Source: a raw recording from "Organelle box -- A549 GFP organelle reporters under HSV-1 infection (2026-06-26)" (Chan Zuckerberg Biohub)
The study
Live A549 human lung adenocarcinoma cells, each well carrying one GFP-tagged organelle marker, are filmed uninfected or with mCherry-tagged herpes simplex virus 1 (HSV-1) at MOI 3, on a spinning-disk confocal.

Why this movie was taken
It is one of 9 uninfected control fields for the ACTB (actin cytoskeleton) marker, to set beside 32 infected fields. No virus was added here. Top left: GFP-tagged ACTB, the archive's maximum projection, which may not span the cells' whole depth. Top right: label-free phase reconstructed from brightfield, one plane. Bottom left: the virus's mCherry channel, one plane. Bottom right: Hoechst (DNA), one plane. There are 7 frames, at 0, 3, 6, 9, 12, 15 and 18 h after virus was added to the infected wells; 0.352 µm per pixel. Cells can move, divide or detach unseen between frames. Fluorescence is shown at fixed contrast with gamma 0.7, and the brightest parts can saturate. Bleaching, drift and focus are not corrected. Fields of one well may overlap and are not independent replicates. The field was not chosen for what it shows and may be uneventful.

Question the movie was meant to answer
Without virus, how do the cells, their GFP-tagged ACTB and their nuclei look over 18 h, and what, if anything, changes?

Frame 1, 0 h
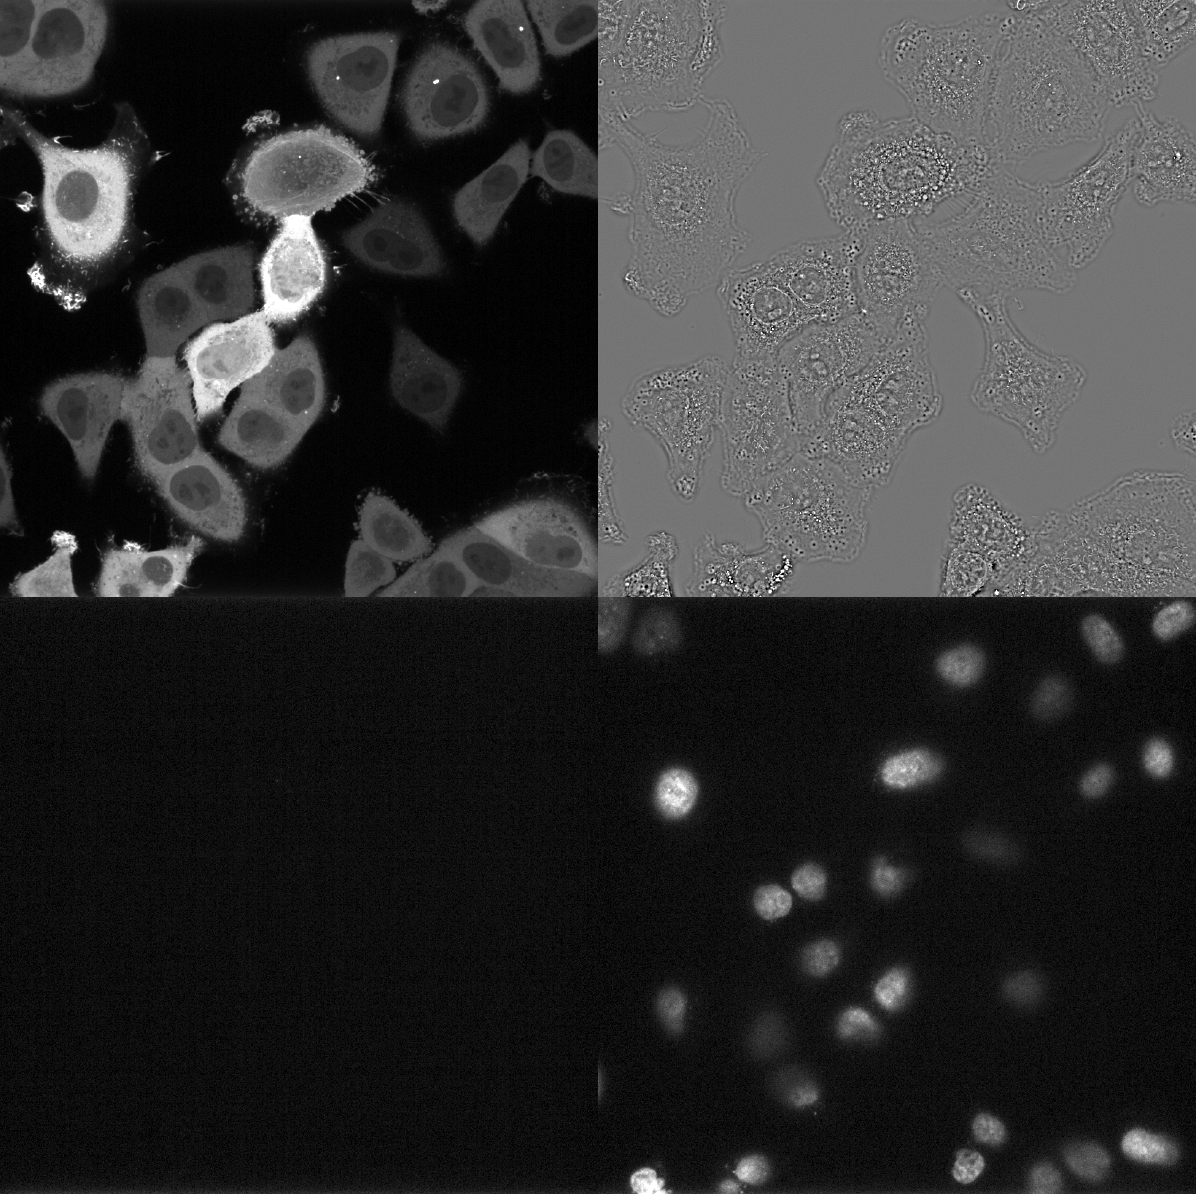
These A549 cells are lung epithelial tumour cells that crawl, spread and divide by turning over β-actin: monomers join filaments at the membrane, push it outward, then return to a soluble pool. GFP-ACTB reports both pools, though tagged actin often enters filaments less readily than native actin. HSV-1 is known to remodel host actin and nuclei, so this uninfected field shows what 18 h of culture alone does; as expected, the mCherry channel holds no cell-associated signal.

The cells are now spread, in small islands with open substrate between them. In most, GFP-ACTB is diffuse in the cytoplasm and weaker in the nucleus, with nucleoli fainter still, which suggests a large soluble pool. Stress fibres are scarce, perhaps because the projection misses the basal cortex. Filamentous actin is clearest at edges: crumpled ruffles on the bright cell at the left and the cells along the lower border, and fine filopodia or retraction fibres on the large domed cell, whose surface carries short protrusions and faint cables. Phase shows thin lamellae reaching beyond the GFP-rich cell bodies. Brightness differs severalfold between neighbours, probably from unequal reporter expression. Hoechst shows smooth, interphase-like nuclei and no clear mitotic figure; several close pairs could be binucleate cells or recent sisters.

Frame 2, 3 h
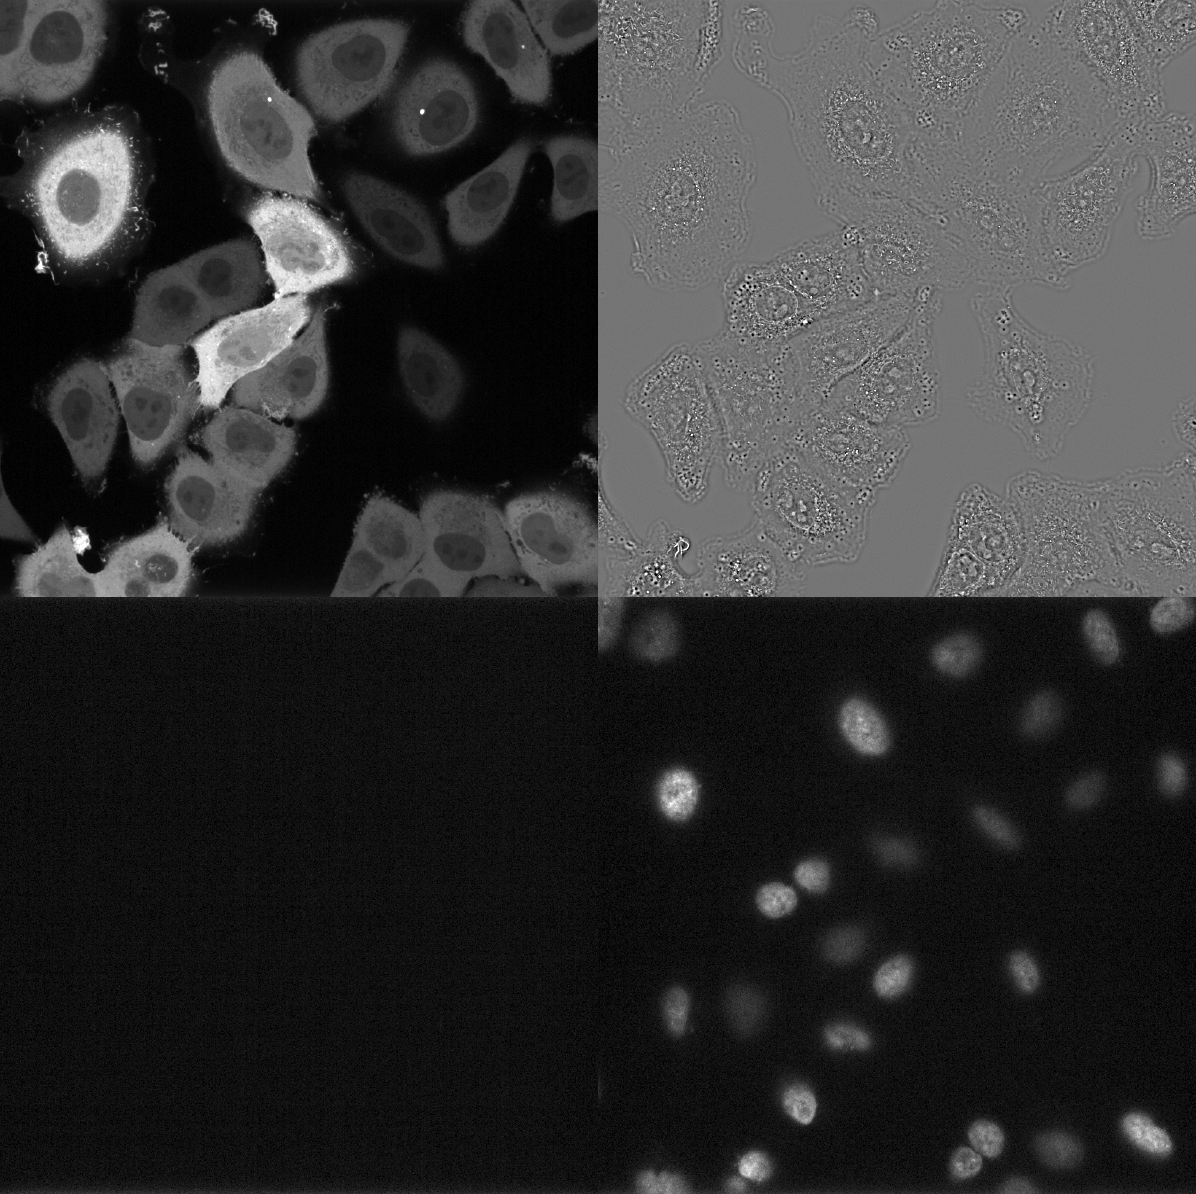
The cells are crawling and respreading, with actin assembly probably driving new edges forward while contractility draws old ones in. The large domed cell has flattened and moved up and away from its bright neighbour, taking its nucleus along. Phase shows it now has a long lamella toward the open substrate, with GFP-ACTB ruffles beyond the cell body, so it probably polarised that way. Its surface protrusions and cables are gone and its nucleus is now distinct in GFP, though a different projection depth could add to this. The bright neighbour has lost its narrow neck and widened. The bright cell at the left has withdrawn its upper extensions and most of its lower ruffle, keeping a smoother lamella.

Within the central island, two nuclei that seemed to share one cytoplasm now lie in separate cells with a ruffled gap between them, so that pair was not binucleate; the dim pair above stays together. Nuclei remain interphase-like, and mCherry remains empty.

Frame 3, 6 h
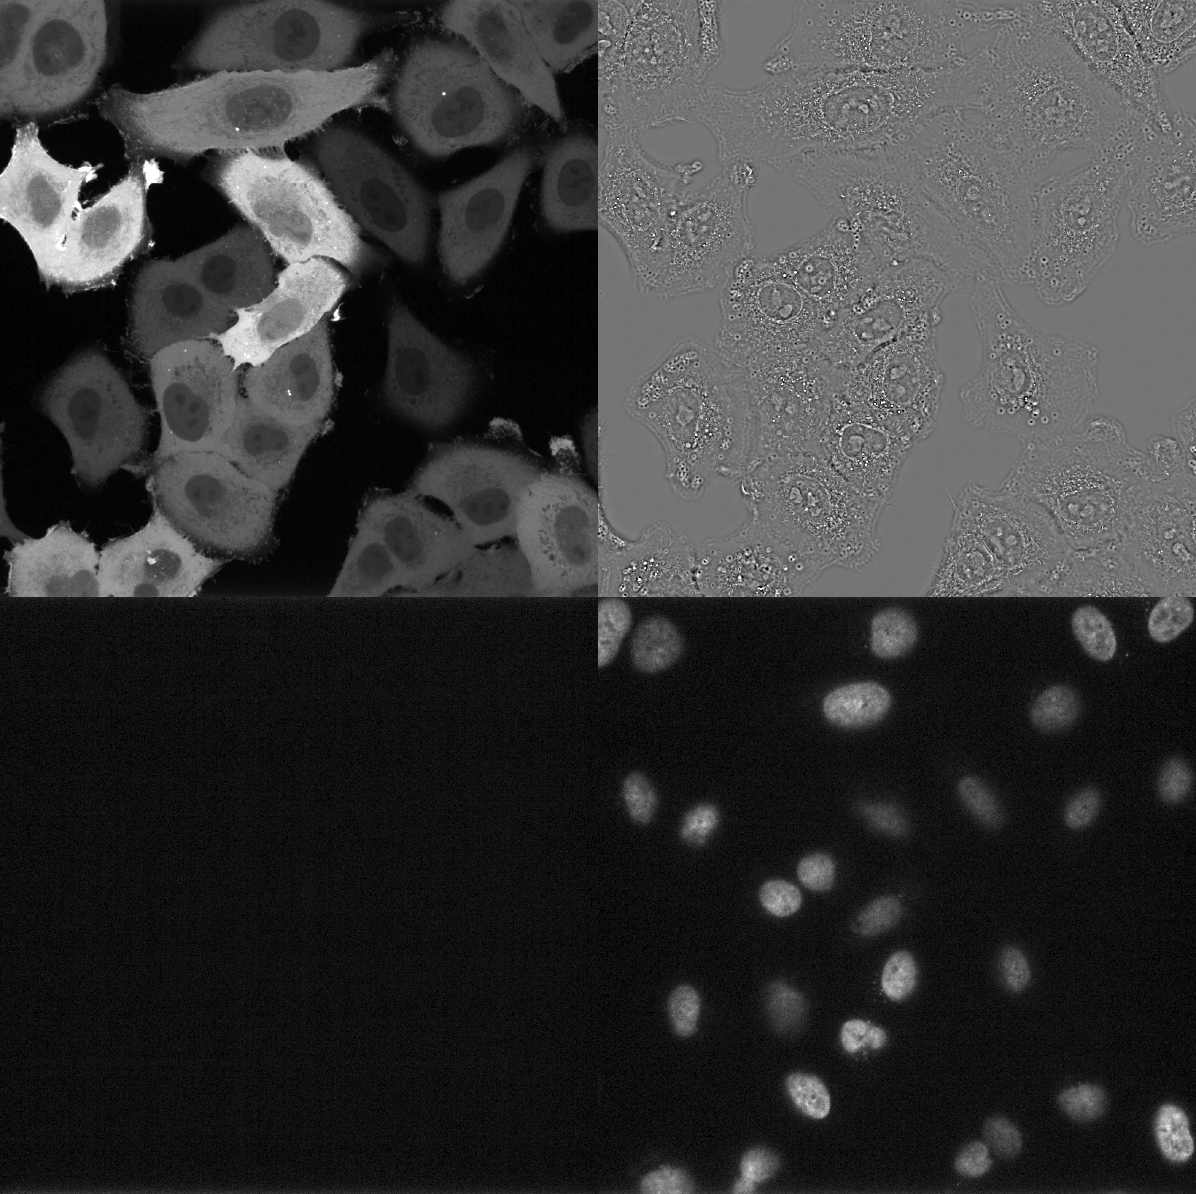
The bright cell at the left has most likely divided. Its single large nucleus has been replaced by two smaller ones in adjoining cells with matching, high GFP-ACTB, as expected if sisters split one cytoplasm. At 3 h it was still spread with an interphase nucleus, so rounding, mitosis and respreading would all fit unseen within this interval; a bright cell entering from outside is possible but less likely. Actin is now concentrated in ruffles along the sisters' facing edges and at an outer corner, probably as they respread and pull apart.

The formerly domed cell has stretched into a spindle lying crosswise, with its nucleus realigned to the new long axis and faint lengthwise actin striations, suggesting tension along that axis. The central island has closed the ruffled gap, and its cells now meet at narrow seams, while gaps have opened between the cells at lower right. The dim pair still stays together, and mCherry remains empty.

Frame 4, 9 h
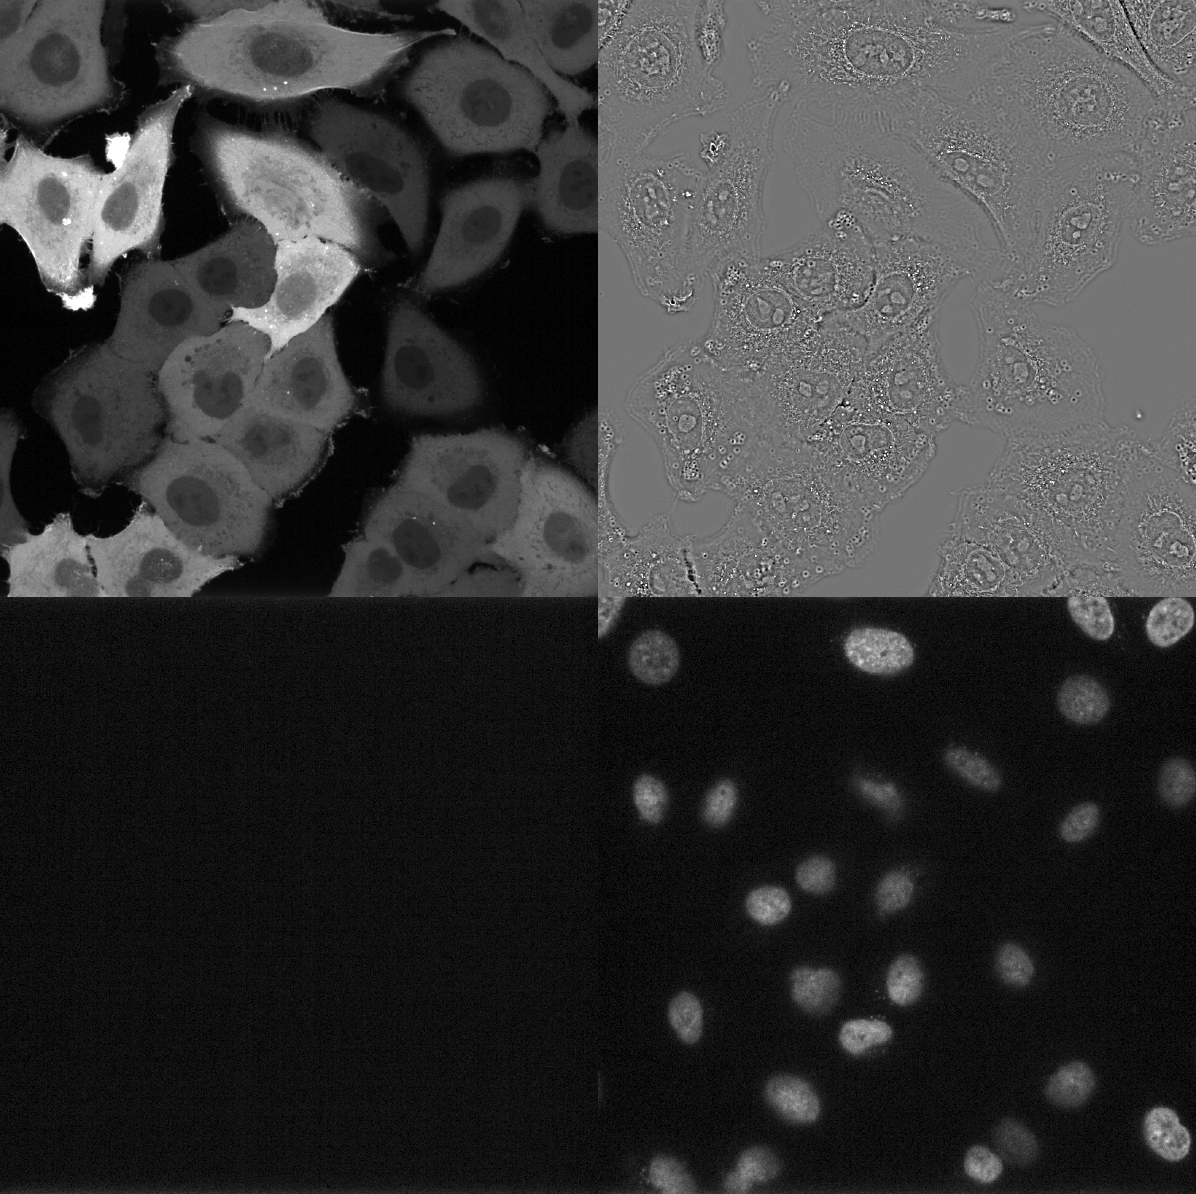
The presumed sisters are finishing their separation by crawling apart. Each has elongated, and only a narrow seam joins them, crossed by thin bridges at its lower end. GFP-ACTB is now intense in compact ruffles at both ends of that contact, probably sites of rapid assembly and membrane folding. Their persistent pairing and similar brightness support division over entry of a new cell.

The spindle cell has migrated about 20 µm, mostly upward, carrying its nucleus and drawing out a long tail; fine fibres on its departed side are probably retraction fibres. Its upper neighbour's nucleus has left the field.

The island is growing by contact: the isolated dim cell at its left has spread and joined it, and the lower-right cells have largely closed their gaps. The dim pair's nuclei have moved apart with a faint boundary between them, so they are probably two cells. One island nucleus now looks notched, but it is not condensed and keeps clear nucleoli in phase, and I see no mitotic figure. mCherry remains empty.

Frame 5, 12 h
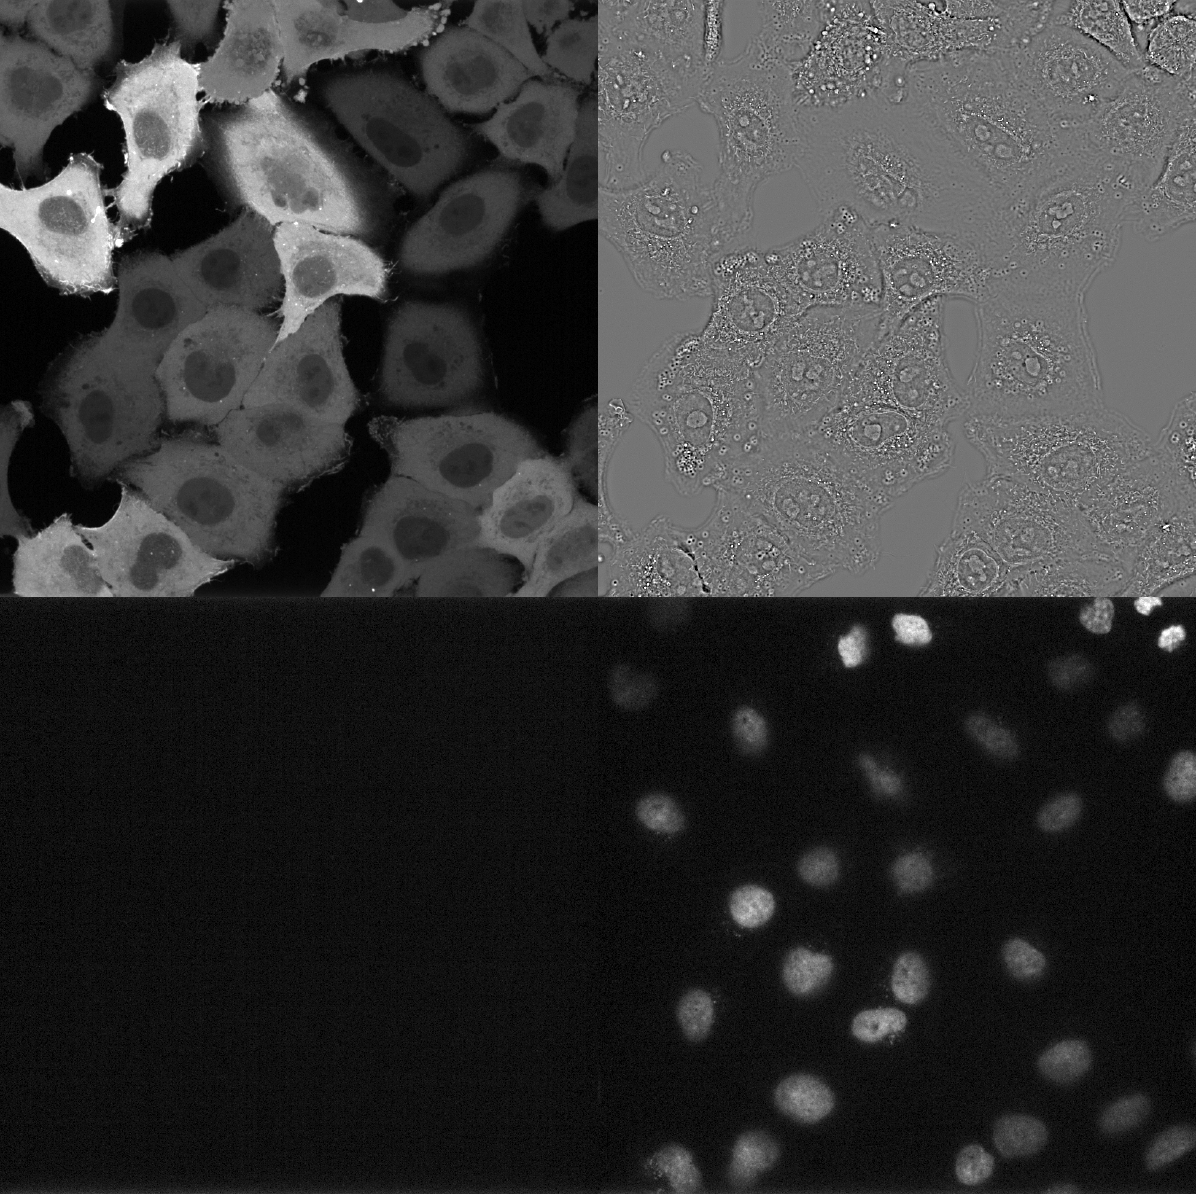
The cells are now proliferating as well as crawling. The spindle cell has most likely divided: its one large nucleus, about 320 µm², has been replaced by two of about 130 µm², Hoechst-bright and irregular, in adjoining cells of similar GFP-ACTB level. Their compact chromatin suggests recent mitotic exit, with decondensation perhaps incomplete. One presumed daughter has an extension ending in small blebs or ruffles. A compact pair at the upper-right corner, and two smaller nuclei replacing one in both the brighter lower-right cell and an upper-right cell, suggest three further divisions, though cells could also have entered. Mitosis itself fell between frames.

The earlier presumed sisters have largely separated. One nucleus has travelled about 28 µm, mostly upward, and thin strands, probably retraction fibres, span most of the gap. Their intense actin ruffles have gone, leaving finely spiked edges, so those were transient assemblies.

The bright island cell has extended a filopodia-fringed edge toward open substrate. The notched nucleus keeps its shape and its nucleoli, arguing against a mitotic stage. mCherry remains empty, so these changes need no virus.

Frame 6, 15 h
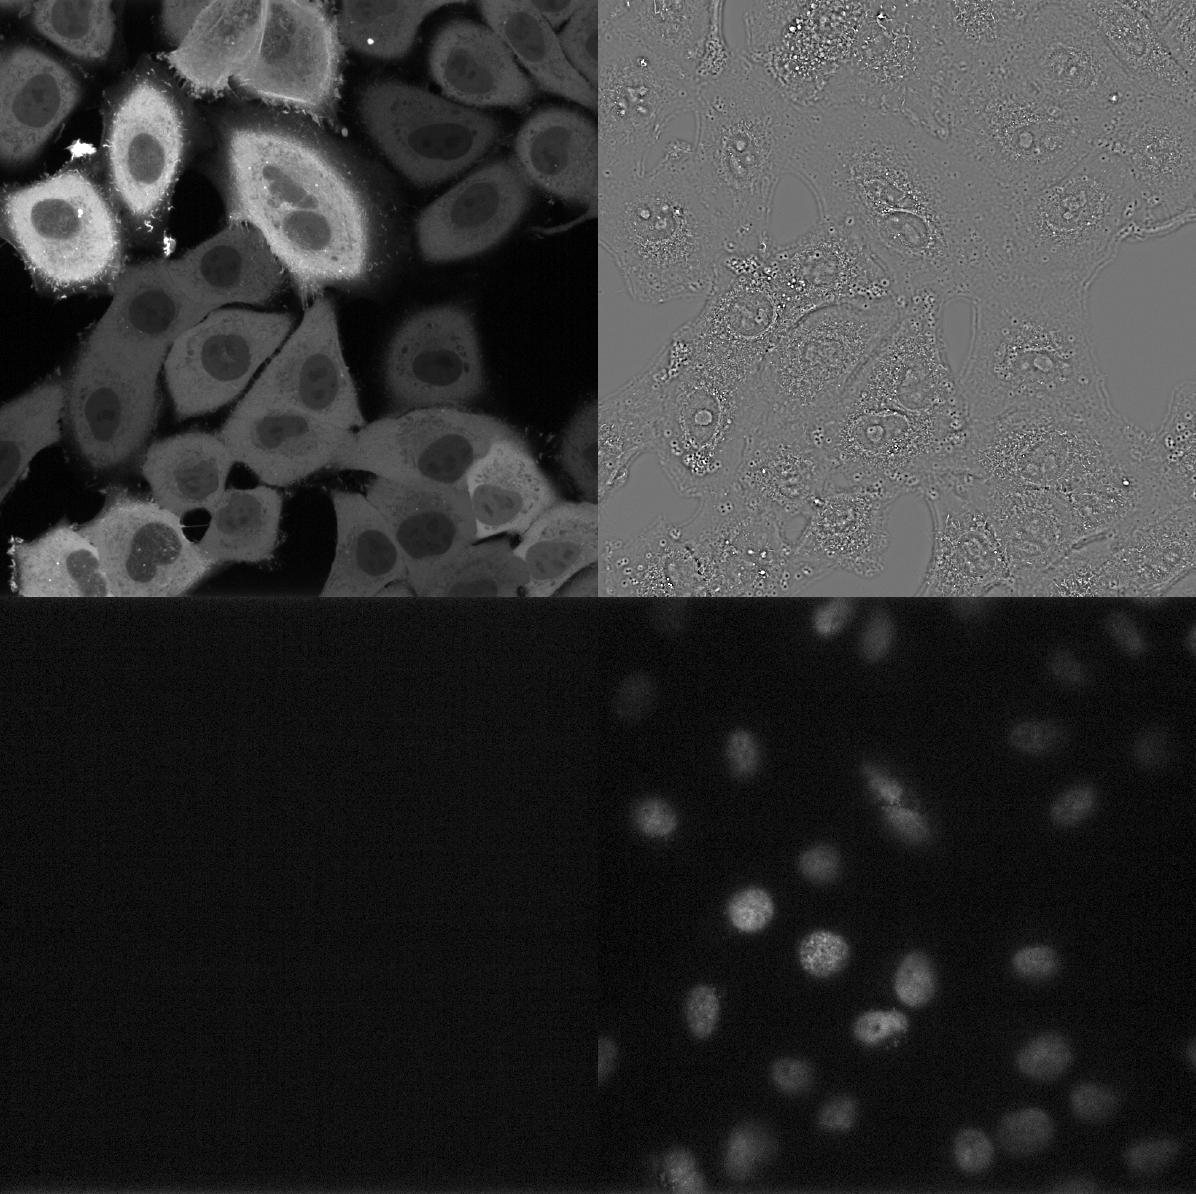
The cells are still dividing, and earlier daughters are completing mitotic exit. Below the central island, one large nucleus has been replaced by two of about half its area in adjoining cells of similar GFP-ACTB level, so that cell most likely divided unseen. The upper pair's nuclei are now smoother and have dimmed more than the general fall in Hoechst in this frame, as expected of decondensing chromatin, though focus may contribute; the two cells meet at a straight junction.

The left-hand sisters are re-forming contact through thin lamellae. Their GFP-rich bodies look compact, but phase shows both still broadly spread, with lamellae now filling most of the space between them, and faint GFP-ACTB extends there too. Intense actin clumps lie where these lamellae border open substrate, so they are probably edge ruffles.

The bright island cell no longer has its own outline; its nucleus has probably moved about 18 µm and now lies beside its neighbour's lobed nucleus within what looks like one cytoplasm. Overlap, engulfment or spontaneous fusion could explain this, and the projection cannot separate them.

The notched nucleus has rounded, its Hoechst is granular, and its nucleoli are no longer distinct in phase, so prophase is likely. GFP-ACTB has drawn back from its right neighbour, leaving fine bridges, while a lower-right cell has joined the island. mCherry remains empty.

